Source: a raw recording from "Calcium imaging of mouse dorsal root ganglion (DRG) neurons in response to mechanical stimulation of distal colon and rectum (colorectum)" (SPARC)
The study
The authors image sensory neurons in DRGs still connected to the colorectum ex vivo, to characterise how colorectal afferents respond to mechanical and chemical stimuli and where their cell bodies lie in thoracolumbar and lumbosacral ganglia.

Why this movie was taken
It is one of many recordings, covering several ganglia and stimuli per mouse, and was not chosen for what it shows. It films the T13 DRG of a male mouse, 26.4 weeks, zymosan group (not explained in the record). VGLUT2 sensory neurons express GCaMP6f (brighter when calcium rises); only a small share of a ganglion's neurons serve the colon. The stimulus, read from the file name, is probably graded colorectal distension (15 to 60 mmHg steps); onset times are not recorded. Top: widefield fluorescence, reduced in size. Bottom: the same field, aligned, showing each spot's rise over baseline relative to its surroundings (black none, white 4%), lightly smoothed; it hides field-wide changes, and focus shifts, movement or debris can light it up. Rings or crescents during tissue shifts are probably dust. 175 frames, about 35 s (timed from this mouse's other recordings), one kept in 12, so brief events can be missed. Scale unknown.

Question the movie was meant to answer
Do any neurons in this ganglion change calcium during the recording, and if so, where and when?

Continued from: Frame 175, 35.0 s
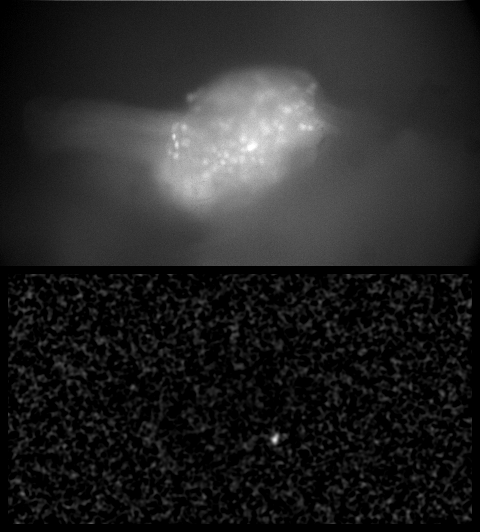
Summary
Stretch or irritation of a sensory ending triggers spikes. If these invade the soma in the ganglion, calcium enters through voltage-gated channels and GCaMP6f brightens, then dims as pumps and mitochondria clear the load. Most of this T13 ganglion stayed quiet, but a few soma-sized sites changed, mostly one or two at a time. A trunk-side marginal spot rose from about 7% to 14% over baseline by 4 s, stayed high with slow swings, fell from 10.3 to 14 s, returned more weakly at 14.5 s and was gone by about 18 s. A central spot rose briefly at 2.2, 3.4, 6.0 and 26.5 s. A broad flank spot rose and fell from 10.5 to 14 s and returned faintly from 32.2 s. An upper-edge spot was weakly active from about 11 s, with peaks at 13.3, 19.5 and 23.1 s. A far-end spot rose weakly at 6.6, 13.5, 15.9 and 19.5 s. A compact flank spot, four to five soma widths from the broad one, appeared at 30.2 s and stayed raised, with dips, to 35.0 s. Arcs from about 25 to 29.8 s match the largest tissue displacement and were probably dust.

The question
Yes, probably. Four or five sites behave like neurons changing calcium: the marginal spot (0 to about 14 s and 14.5 to 18 s), the late flank spot (30.2 s to the end), the upper-edge spot (about 11 to 26 s), the broad flank spot (10.5 to 14 and 32.2 to 35 s) and, more weakly, the central spot. Their raw brightness changes (about 3 to 12% when averaged over three frames) exceed the largest, 1.7%, at 318 points elsewhere in the ganglion. The marginal spot is as wide as a soma, so it is not a faulty pixel, and it changed while the tissue was nearly still. The far-end spot is less certain, because it lies at the margin beside a changing surface mark. The central and late flank sites also brighten in this ganglion's shear recording, and the central, upper-edge and far-end sites in another recording labelled as distension. No large group was recruited. In a similar preparation each pressure step lasted 5 s (PMC6513768), but onset times are missing here and no shared 5 s staircase is visible, so none can be called a distension response. Weak, deep, brief or field-wide activity could be missed.

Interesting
1. The late flank spot rose in steps, dipped and recovered while staying well above baseline. This could be repeated groups of spikes. The same site is active under shear, as a muscular-mucosal afferent or a spontaneously firing cell would be. Moderate confidence that it is a neuron, low that it is stretch-driven. Longer recordings with logged pressure and teased-fibre electrophysiology would test both.

2. Candidates were mostly active at different times, but the upper-edge and far-end sites rose together twice, near 13.5 and 19.5 s. This could reflect spontaneous firing, different thresholds, a shared drive or a focus change at the margin; zymosan-related excitability is only a guess. Low confidence. Repeated distensions, no-stimulus recordings and control mice would separate these, with retrograde tracer from the colorectum identifying colonic cells.

3. The upper-edge spot's largest rise took about 1.5 s and its fall nearly 3 s, the asymmetry expected of a calcium transient, although small tissue shifts overlap the fall. Moderate confidence in a bursting soma. A calcium-insensitive red reference, z-stacks and blocking spikes with tetrodotoxin plus a blocker of resistant sodium channels would test it.

